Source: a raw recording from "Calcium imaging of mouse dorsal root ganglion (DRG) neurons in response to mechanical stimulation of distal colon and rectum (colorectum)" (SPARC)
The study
The authors remove mouse colorectum with its spinal nerves and T12 to S1 DRGs, keep them in warm Krebs solution, stimulate the colorectum mechanically (distension, mucosal shear) and then chemically, and record which DRG neurons respond and where they lie.

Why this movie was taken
It is one of many recordings made to characterise colorectal afferents across ganglia; nobody chose it for what it shows, and it may be uneventful. It shows a live T12 DRG, still connected to the colorectum, of mouse 20200312 (female, 21.7 weeks, zymosan group). The stimulus, read from the file name, is fluid flow along the colorectal lining; onset times are not recorded. VGLUT2 sensory neurons express GCaMP6f (brighter when calcium rises); only a small share serve the colon. Widefield. Top: fluorescence, reduced in size. Bottom: same field, aligned, showing each spot's rise over baseline relative to its surroundings (black none, white 4%), lightly smoothed; it hides field-wide changes, and focus shifts, movement or debris can light it up. Rings or crescents there are probably dust. 175 frames, 0 to 34.8 s, one kept in 12, so brief events can be missed. Scale not recorded; the record's pixel size and frame rate do not fit this file.

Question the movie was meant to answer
Does any neuron in this ganglion change its calcium signal during mucosal shear, and if so, where and when?

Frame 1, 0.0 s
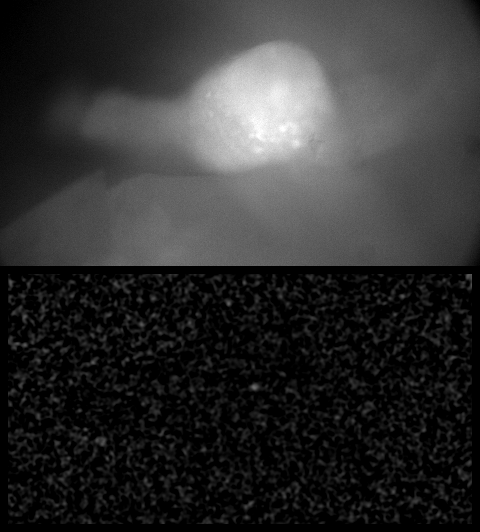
The T12 ganglion is mostly at rest as the recording opens, with one possible exception among its neurons. It forms the bright swelling, and the paler cord leaving one side is probably its spinal nerve or dorsal root. Each VGLUT2 neuron has a soma here and an axon that splits, one branch to peripheral tissue and the other toward the spinal cord. Flow over the colorectal lining should deform the endings of mucosal afferents, open mechanically gated channels and, if depolarisation reaches threshold, fire action potentials. Spikes that invade the soma open voltage-gated calcium channels, and GCaMP6f reports that calcium entry. Because few T12 neurons serve the colon, even a real response may involve one cell or none; zymosan treatment, used in other work to sensitise colorectal afferents, could lower thresholds.

A cluster of somata near one edge of the ganglion stands out from a diffuse glow of out-of-focus cells and neuropil. Their brightness may reflect strong expression, resting calcium or a position near the focal plane, so it is not evidence of firing. Within this cluster one small spot sits slightly above baseline; it could be a neuron with ongoing activity or a slight shift of a bright cell, and one frame cannot decide. Elsewhere the ganglion shows only noise.

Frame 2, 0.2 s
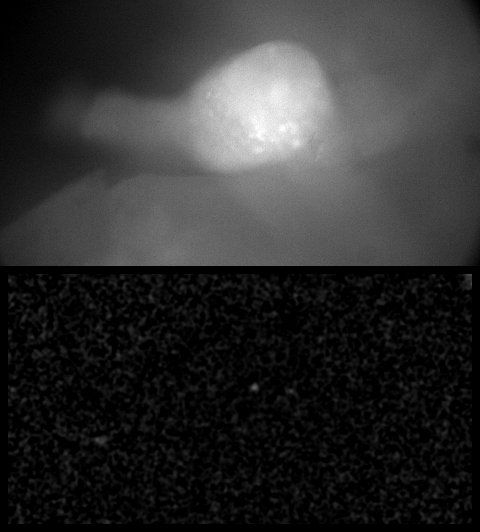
The ganglion stays essentially quiet over these 0.2 s, with no neuron clearly starting a calcium rise. The one small spot among the bright somata is still slightly above baseline in the same place, so random noise is now a less likely explanation. It could be a neuron whose calcium was already raised when recording began: GCaMP6f signals in somata usually take hundreds of milliseconds or more to fall, so a single earlier burst of spikes could still show here, as could continued firing. A small displacement of a bright cell from its average position would persist in the same way. A fainter spot beside a neighbouring bright soma barely exceeds the background and is not yet an event.

Another weak spot lies outside the ganglion, at the notched edge of the adjacent tissue. No DRG somata are expected there, so it is probably slight movement of that edge, which supports caution about the spot inside the ganglion.

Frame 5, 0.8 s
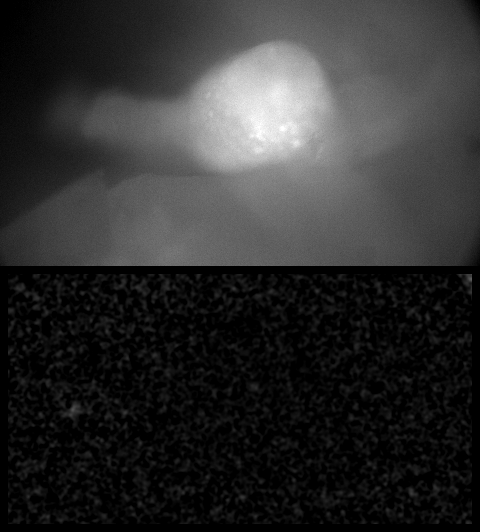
One neuron at the inner border of the bright cluster lets its calcium fall over this interval, and the ganglion comes close to rest. Its soma is about 2.5% brighter than its surroundings at 0.0 s, still close to 2% up at 0.4 s and only 0.5% up by 0.8 s. In other work with this kind of preparation on lower ganglia, GCaMP6f in DRG somata returns to baseline within 1–2 s of a spike [PMC6513768], so this fall fits a neuron whose last spikes came just before or at the start of the recording. The fainter spot beside a bright soma, about 1% up at first, fades over the same period and may be a second, weaker decay. Neighbouring bright somata show no matching change and the ganglion hardly shifts, so shared movement is a poor explanation.

A patch flashes at 0.8 s in the dark gap beside the nerve or root, outside the ganglion, so it is probably drifting material. No neuron has begun a new calcium rise, and whether shear has started is unknown.

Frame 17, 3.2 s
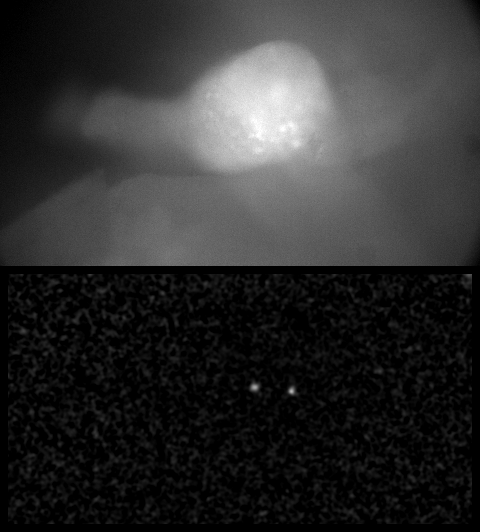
Two neurons at the inner border of the bright cluster now raise their calcium, one after the other. The neuron farther from the nerve or root starts at 1.2 s, is clear by 1.4 s and climbs to about 4% by 3.2 s. The neuron nearer the cord, the one whose signal faded at the opening, returns to baseline by 1.2–1.8 s, starts again at 2.0 s and reaches about 3% by 3.0–3.2 s. Rises that last this long fit repeated spikes. In other work with this kind of preparation on lower ganglia, a single spike usually adds more than 3%, and transients summate above about 0.5 Hz [PMC6513768], so even a few spikes per second could produce them.

The staggered onsets, the flat signal of equally exposed bright somata and the steady contrast of those somata argue against a shared shift or refocusing. Shear could be driving both neurons, but the nearer one was already raised when recording began, and spontaneous firing is possible without a stimulus time.

The patch beside the nerve vanished by 1.2 s, as drifting material would.

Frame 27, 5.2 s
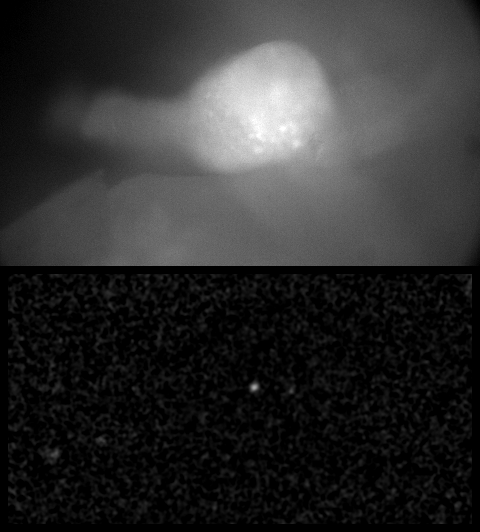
The two neurons now part ways. The one nearer the nerve or root holds its calcium near 3% through 5.2 s, while its partner, farther from that cord, drops from about 4% to 2% just after 3.2 s and declines to about 1% by 5.2 s, weak but not yet at rest. The partner has probably slowed its firing, its pumps and exchangers clearing calcium faster than spikes bring it in. The persistent neuron probably keeps firing, because DRG somata in this kind of preparation usually lose a GCaMP6f signal within 1–2 s [PMC6513768] and one earlier burst would hardly hold it level for 2 s.

Both dip at 3.6 s and then recover a little, the nearer neuron fully, but no bright soma nearby dips with them, so a shared focus or position change explains little of the pattern. A patch beside the notched edge of the adjacent tissue at 5.2 s lies outside the ganglion and is probably moving material. No other soma joins in, and without a stimulus time neither signal can be tied to shear.

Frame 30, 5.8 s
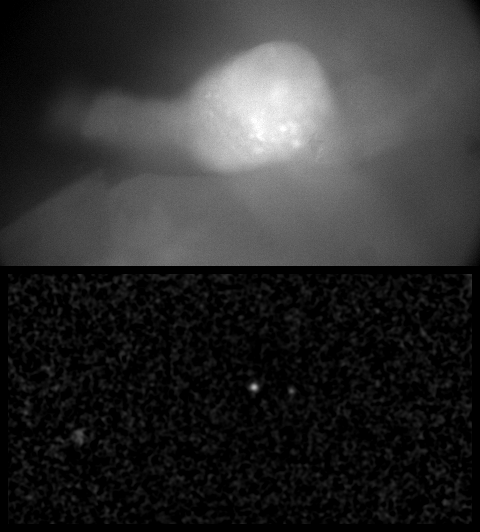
The neuron nearer the nerve or root fires a stronger bout on top of its raised calcium: its signal steps from about 3% to just over 4% at 5.4–5.6 s, the highest yet, and is already easing to 3.5% at 5.8 s. A step of this kind fits one or a few extra spikes adding calcium before the last load is cleared. Its calcium has now been up for almost 4 s, too long for a single burst in somata that usually recover within 1–2 s [PMC6513768], so repeated spiking remains the best reading. Its partner stays weakly raised, averaging about 1–1.5%, with one higher frame at 5.6 s that is too brief to call a new bout. The bright somata around them neither brighten nor lose contrast, so refocusing is unlikely to have produced the step.

Outside the ganglion, a patch travels along the edge of the adjacent tissue toward the notch between 5.2 and 5.8 s. It moves while the two neuronal spots stay in place, as a drifting particle would. Shear timing remains unknown, so the firing could still be spontaneous.

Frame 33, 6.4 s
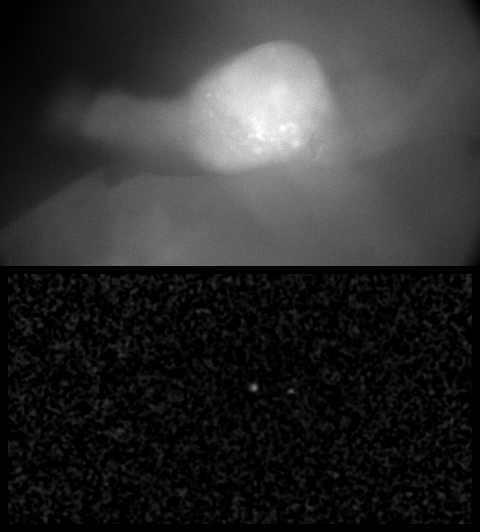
The neuron nearer the nerve or root lets its calcium decline steadily, from about 3.5% at 5.8 s to 3.2% at 6.0 s and 2.6% at 6.4 s, continuing the fall from its 5.4–5.6 s peak. A decline over several successive frames fits spikes coming less often, so that pumps and exchangers clear more calcium than enters; it is not a one-frame flicker. The signal is still clearly raised, so the bout has not ended.

Its partner holds a weak level of about 1.2–1.6% throughout, neither sinking to rest nor recovering, which fits a few sparse spikes. No other soma in the bright cluster joins in.

The patch beside the adjacent tissue is gone by 6.2 s, while the neuronal spots stay in place, which again fits drifting material. Nothing here ties either neuron's activity to shear.

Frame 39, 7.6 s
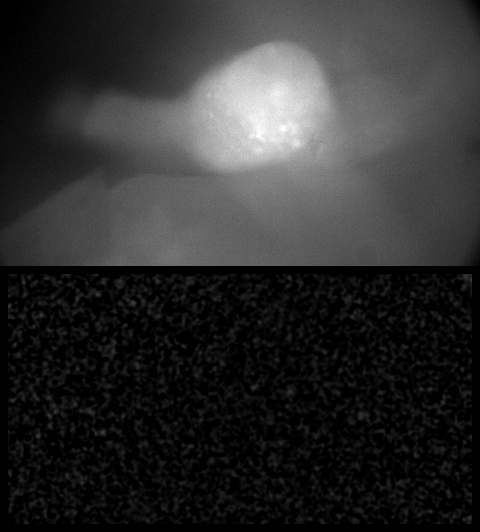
Both neurons let their calcium fall almost to rest. The partner farther from the nerve or root drops below about 1% after 6.6 s and flickers near the noise. The nearer neuron recovers briefly to 3% at 6.8 s, falls to 1.5% at 7.2 s and reaches about 0.9% at 7.6 s, some 5.5 s after its rise began. It has not returned to the level it held before that rise, so a little calcium remains or an occasional spike still arrives.

A fall over about 0.8 s is what a soma does when firing slows sharply: pumps and exchangers clear calcium while GCaMP6f releases it, a recovery usually complete within 1–2 s in this kind of preparation [PMC6513768]. The bright somata keep their contrast, so defocus need not be invoked. No other soma joins in, and whether shear stopped is unknown.

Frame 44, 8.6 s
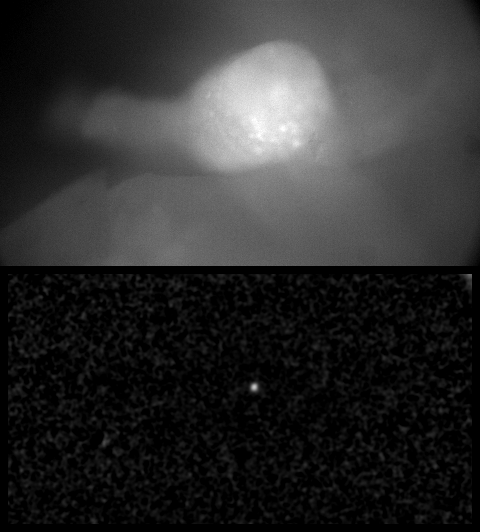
The neuron nearer the nerve or root fires again and gives the steepest neuronal rise so far. Its soma sits at about 1% from 7.6 to 8.0 s, turns up at 8.2 s, reaches 3% at 8.4 s and 4% at 8.6 s. This is a quick climb from a low level, fitting several closely spaced spikes, each adding calcium before pumps and exchangers clear the last. The cell is the same one, at the same place, and its calcium never quite reached rest beforehand, so the lull was a slowing of its activity rather than an end.

The notched tissue edge shows a faint patch by 8.6 s, so something there moves slightly, and the whole field flickers in brightness by 1–2%. Neither can make one soma brighten against its own surroundings: the partner is at rest and the other bright somata stay flat and equally sharp. Renewed firing could be driven by shear or be spontaneous.

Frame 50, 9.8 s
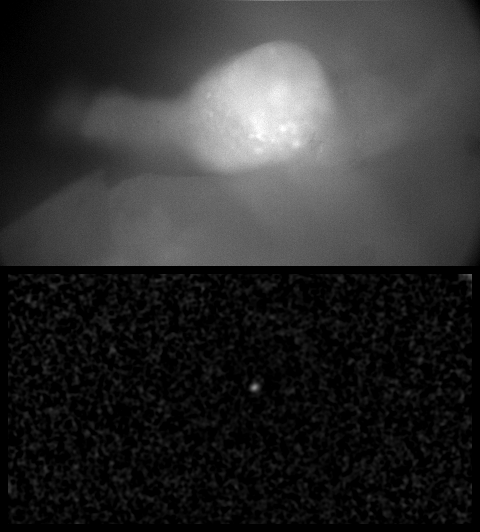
The active neuron nearer the nerve or root peaks at 8.8 s, about 4.5% above baseline, holds a plateau of 3.3–3.9% through 9.6 s, then falls to 2.5% at 9.8 s. The plateau fits continued spiking, with entry through voltage-gated channels roughly matched by pumps and exchangers; the drop at its end probably marks firing that has slowed or stopped. The bright somata are no softer at 9.8 s, so focus does not account for the drop.

The patch at the notched tissue edge disappears by 9.2 s and the flicker of the whole field continues, yet the neuron follows neither, which strengthens the case for real calcium activity. Its partner and the other bright somata stay essentially flat, so activity remains confined to one cell. Without a stimulus time, shear-driven and spontaneous firing still cannot be separated.

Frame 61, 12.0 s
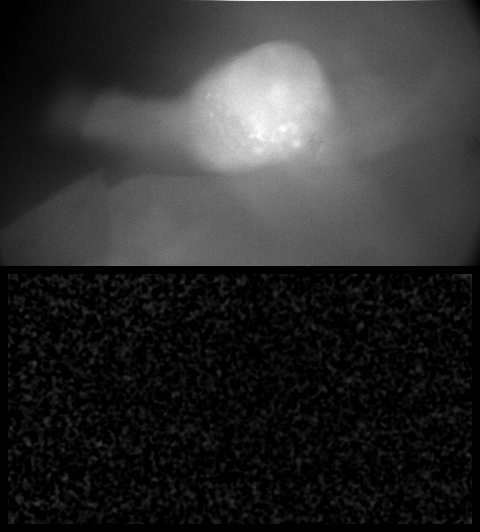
The active neuron ends this calcium episode and the ganglion returns to rest. Its soma falls from 2.5% at 9.8 s to 1% at 10.2 s, keeps a small tail of about 0.8% at 10.4–10.8 s and reaches baseline near 11.2 s, about 3 s after the rise began. The decay has a time constant of roughly half a second, which fits a neuron that has stopped firing, with voltage-gated entry ended while pumps and exchangers clear calcium and GCaMP6f dims. The partner shows a slight, brief rise of about 1% at 9.8–10.2 s, perhaps a single weak event.

The bright somata keep their contrast through 12.0 s, so the loss of signal is not a loss of focus. The neuron stays at baseline from 11.2 to 12.0 s and no other soma takes over. Its activity so far comes in separate episodes, but whether shear gates them is unknown.

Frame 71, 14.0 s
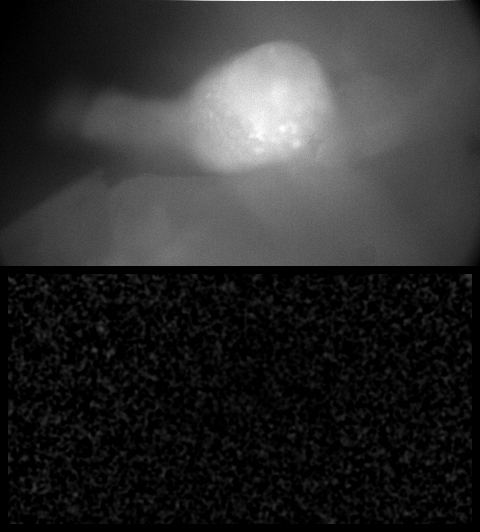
The neuron nearer the nerve or root fires weakly once more, then falls silent. After about 1.2 s at baseline its soma rises by about 1% at 12.4 s, holds that level to 13.2 s and is back at rest by 13.4 s, and no control area of the ganglion does the same. So brief and small a rise fits one or very few spikes, seen through the haze of out-of-focus cells. It makes a third, weaker episode in the same cell, each separated by a lull, so the neuron is firing intermittently rather than giving one sustained response. Falling drive from shear, adaptation or an irregular spontaneous rhythm could all produce that pattern.

The bright somata keep their contrast throughout, so a focus change does not explain the rise. No other neuron joins in, and the faint specks beside the nerve or root at 14.0 s lie outside the ganglion and are probably noise or drifting material.

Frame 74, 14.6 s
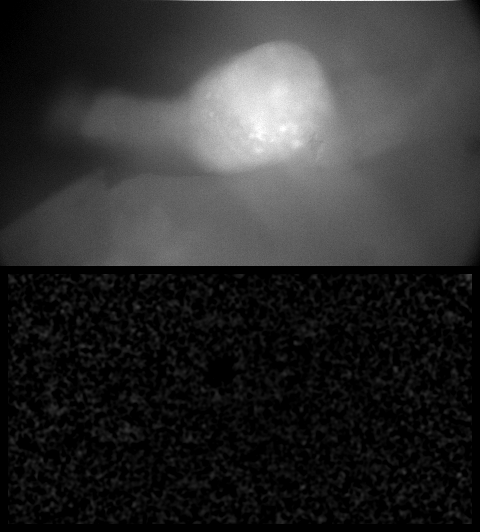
The neurons of the ganglion stay at rest through 14.6 s, with no soma raising its calcium. The nerve-facing neuron has been quiet since its small rise ended at 13.4 s, and its partner and the other bright somata also remain in the noise. A silence of little more than a second is no longer than the lulls between its earlier episodes, so it does not yet show that activity has ended.

A small area of the ganglion near the exit of the nerve or root drops about 3% below its usual level at 14.6 s. It spans two to three soma widths and was normal 0.2 s earlier. Resting neurons have little calcium to lose and could not clear it so fast, so material passing over the ganglion is the likely cause. A bright patch beside the notched tissue edge at 14.4 s, gone from the fluorescence by 14.6 s, may be the same kind of material.

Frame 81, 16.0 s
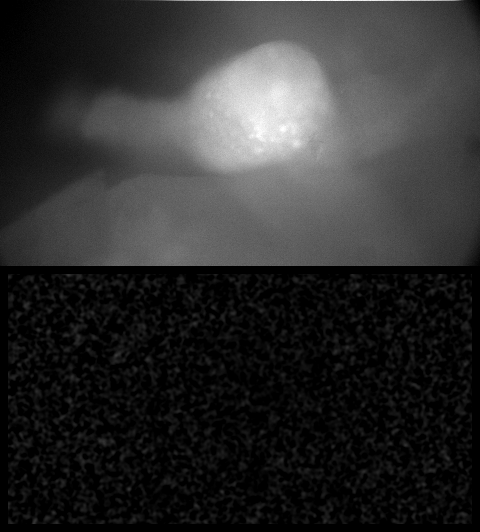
The ganglion's neurons stay at rest through 16.0 s, with no soma in the bright cluster rising above the noise. The nerve-facing neuron has now been silent for nearly 3 s, longer than any lull since 2.0 s. In other work on lower ganglia, one spike usually gives a signal of more than 3% that takes 1–2 s to fade [PMC6513768], so the cell has probably fired few or no spikes since. Without a stimulus time this cannot separate the end of shear or adaptation from a pause in spontaneous activity.

The dip near the exit of the nerve or root has already gone by 14.8 s, so it lasted well under half a second. So brief and broad a loss fits passing material and supports the view that it was not falling neuronal calcium.

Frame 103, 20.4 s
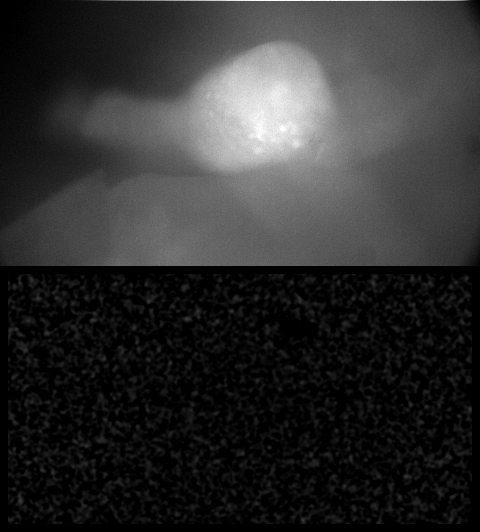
The ganglion's neurons stay at rest through 20.4 s, with no soma in the bright cluster rising above the noise. The nerve-facing neuron has now been silent for about 7 s, far longer than the lulls between its episodes. Firing at the earlier rate is therefore ruled out, but the end of shear, adaptation and a pause in spontaneous activity all remain possible.

At 20.2 s an area of the ganglion away from the bright cluster drops by nearly 4%, with a brighter rim on one side, and is back to normal by 20.4 s in the fluorescence. It is four to five soma widths across, and none of its cells had shown raised calcium that could fall. Like the dip near the nerve exit at 14.6 s, it fits material passing over the ganglion rather than neuronal inhibition.

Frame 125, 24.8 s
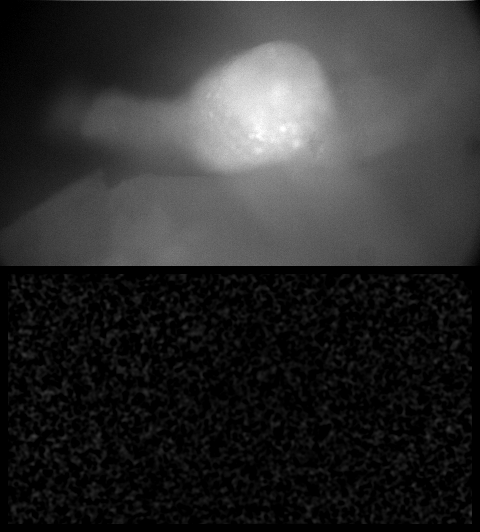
The ganglion's neurons stay at rest through 24.8 s. The nerve-facing neuron has now been without a clear calcium rise for more than 11 s, and neither its partner nor any other soma in the bright cluster rises above the noise. The bright somata keep their contrast, so defocus is a poor explanation for this silence. Because a single spike usually leaves a signal lasting 1–2 s in such somata [PMC6513768], the cells are probably firing very little or not at all, although a spike giving well under 1% could be missed.

Another dip, of about 4%, appears at 23.4 s near the exit of the nerve or root, close to where the 14.6 s dip lay, and is gone 0.2 s later. Short, isolated losses in tissue with no prior calcium rise again fit passing material better than neuronal inhibition. Whether shear is still running remains unknown.

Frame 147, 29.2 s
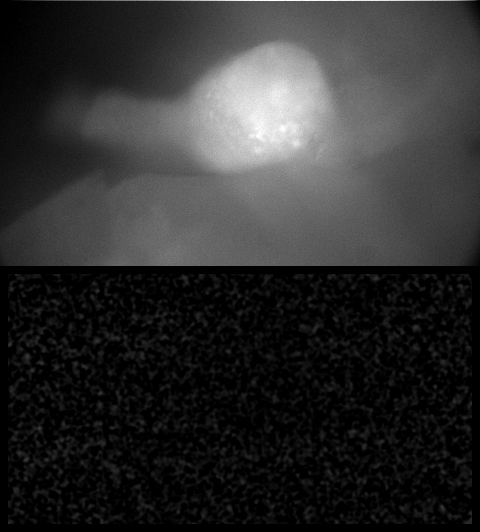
The ganglion's neurons stay close to rest through 29.2 s, with no clear calcium rise. The nerve-facing neuron may stir very slightly: its soma averages about 0.6% above baseline between 26.4 and 28.0 s, more than comparable areas of the ganglion but little more than half its weakest earlier episode. That could be an occasional spike or slow baseline drift, and it is too small to count as an event. Otherwise the cell has now gone nearly 16 s without a clear rise. The bright somata are as sharp at 29.2 s as at 24.8 s, so a larger signal would not have been hidden.

The brief dips seen earlier do not return, and the faint patch near the notched tissue edge at 27.0 s hardly exceeds the noise. This long quiet fits a response that ended or adapted, but equally a spontaneously active cell between bouts, and no neuron shows a rise that could mark shear starting.

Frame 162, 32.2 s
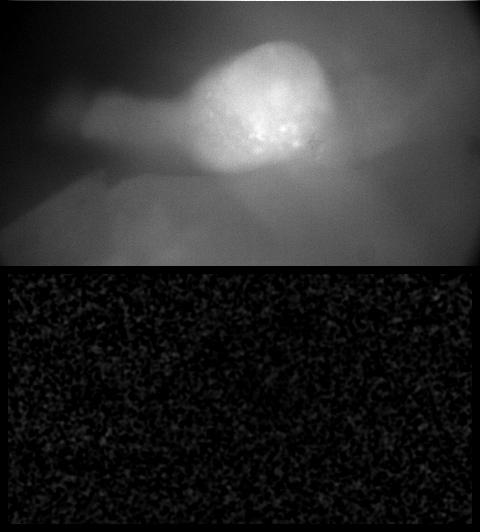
The ganglion's neurons stay at rest through 32.2 s, with no soma in the bright cluster rising above the noise. The nerve-facing neuron has now gone nearly 19 s without a clear rise, so it is probably firing very little or not at all. The bright somata keep their contrast, so even a rise as small as the 12.4–13.2 s one should still have been seen if it lasted a second; a shorter or weaker one could be missed.

A broad faint patch crosses beside the notched edge of the adjacent tissue at 29.8–30.0 s, outside the ganglion, so material is still drifting past although the neurons are quiet. Movement in the bath and neuronal activity therefore do not simply go together, which weakens the idea that one disturbance caused both early on. Whether flow was running then or now is unknown.

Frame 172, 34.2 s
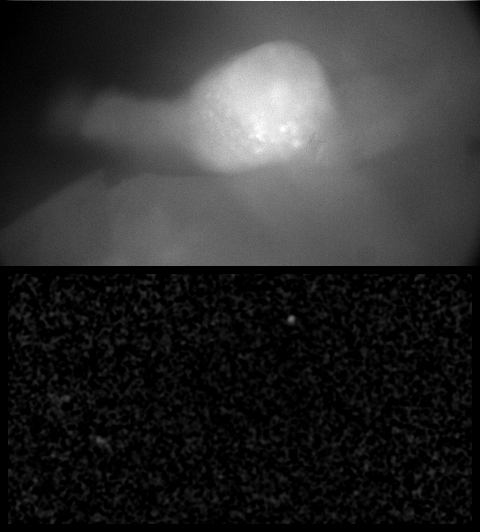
A different neuron may be starting to raise its calcium, on the side of the ganglion opposite the bright cluster and just inside its margin. A compact, soma-sized spot first shows there at 33.8 s, about 1% above baseline, and climbs to 2.7% by 34.2 s, where nothing stood out just before. Spikes reaching a soma could produce this rise. No distinct cell body is visible at that place, so the source could be a deeper or dimmer neuron; a bright particle settling over the ganglion is the alternative. It overlaps the area that dipped at 20.2 s, but that loss was several times wider and was over within half a second.

The notched tissue edge also brightens from 32.6–32.8 s and stays up, and a faint patch appears by the far end of the nerve or root at 34.2 s, so slight movement is present outside the ganglion. A moving border would more likely give a streak than a round spot, but movement is not excluded. The nerve-facing neuron and its neighbours stay silent, so this is not a return of the earlier activity, and its link to shear is unknown.

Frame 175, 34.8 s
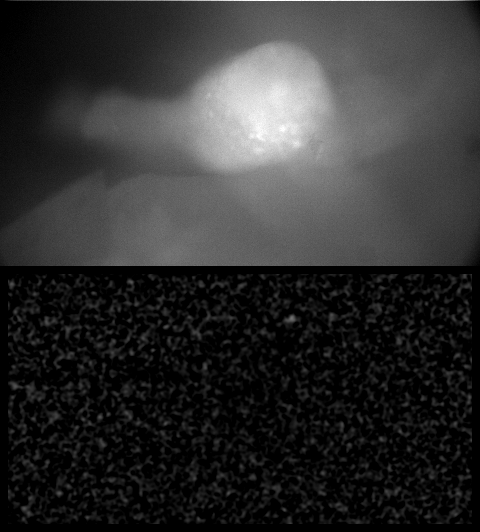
The possible new neuron, near the ganglion margin opposite the bright cluster, keeps its calcium signal to the end of the recording. Its spot stays in place and holds a plateau of 2.5–3% from 34.2 to 34.8 s, with no sign of decay. In width it matches the nerve-facing neuron's signal. A second at one position with a steady climb and plateau makes a passing particle unlikely, because the material that crossed the ganglion earlier did so within half a second. The spot also outlasts the patch by the far end of the nerve or root, so it does not simply follow movement there. One or a few spikes would fit, but no soma is distinct at that place and the recording ends before any decay could confirm it.

The nerve-facing neuron remains silent. Its activity before 13.4 s is still the clearest in this recording; without a stimulus time, neither cell can be called shear-sensitive.

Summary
In this T12 ganglion, spikes that reach a VGLUT2 neuron's soma should open voltage-gated calcium channels. GCaMP6f then brightens until pumps and exchangers clear the calcium. Most neurons showed no detectable change. At the inner border of the bright cluster, the nerve-facing soma was already raised at 0.0 s and fell to baseline by about 1.2 s. Its partner rose from 1.2 s to about 4%, dropped after 3.2 s and faded to rest by about 8 s. The nerve-facing soma rose again from 2.0 s, peaked near 4% at 5.4–5.6 s and fell to about 1% at 7.6–8.0 s. It climbed again from 8.2 s to 4.5%, reached baseline near 11.2 s, gave a last small rise of 1% at 12.4–13.2 s, then stayed essentially quiet. A soma-sized spot near the opposite margin rose to 2.5–3% at 33.8–34.8 s. Intermittent spiking is the likeliest account of the two cluster cells. Focus or movement explains little: neighbouring bright somata stayed flat and sharp, and the ganglion shifted by less than a tenth of a soma width.

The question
The movie answers this partly. One neuron, on the nerve-facing side of the bright cluster, very probably changed its calcium at 0–0.8, 2.0–7.4, 8.2–10.8 and 12.4–13.2 s. The best evidence is 8.2–9.8 s, when it rose alone. Its partner probably did so at 1.2–6.6 s. The marginal spot at 33.8–34.8 s is a plausible third cell, cut off by the end. Nothing shows that mucosal shear caused any of this: stimulus onset is unknown, the nerve-facing cell was active in the first frame, and no cell is shown to serve the colon. In this ganglion's distension recording at the same focal layer, both cluster cells also waxed and waned, the partner from the first frame to about 7 s and the nerve-facing cell near 12–15 and 22–23 s. Ongoing spontaneous activity is therefore at least as likely as a shear response.

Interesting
First, the nerve-facing neuron is intermittently active in three recordings: this one, the distension recording, and weakly in a shear recording focused on another layer. In other work, colorectal mucosal afferents are generally silent at rest, answer light stroking with a brief burst and ignore distension, and mouse afferents sensitive to both stimuli are absent from the splanchnic supply that thoracolumbar ganglia carry [PMC6288476]. Its pattern suits that description poorly. Spontaneous spikes become commoner in S1 ganglia after a different colonic inflammation [PMC4602093], so zymosan could contribute. Confidence is moderate. Recording without stimulus, then blocking the nerve with lidocaine, would test it.

Second, its partner rose within a second of it here, which might suggest shared input or coupling; colonic inflammation increases gap-junction coupling among satellite glia [PMC4602093]. But in the distension recording the two cells were active at different times, so tight coupling is unlikely. Confidence is low. Longer recordings with and without gap-junction block would help.

Third, the late marginal spot overlaps the area that dipped at 20.2 s, but the dip was several times wider and lasted one kept frame, as passing material would, whereas the spot climbed, held its place and matched a soma in width. A neuron is the likelier source, with low to moderate confidence. A longer recording with a calcium-independent reference fluorophore would settle it.

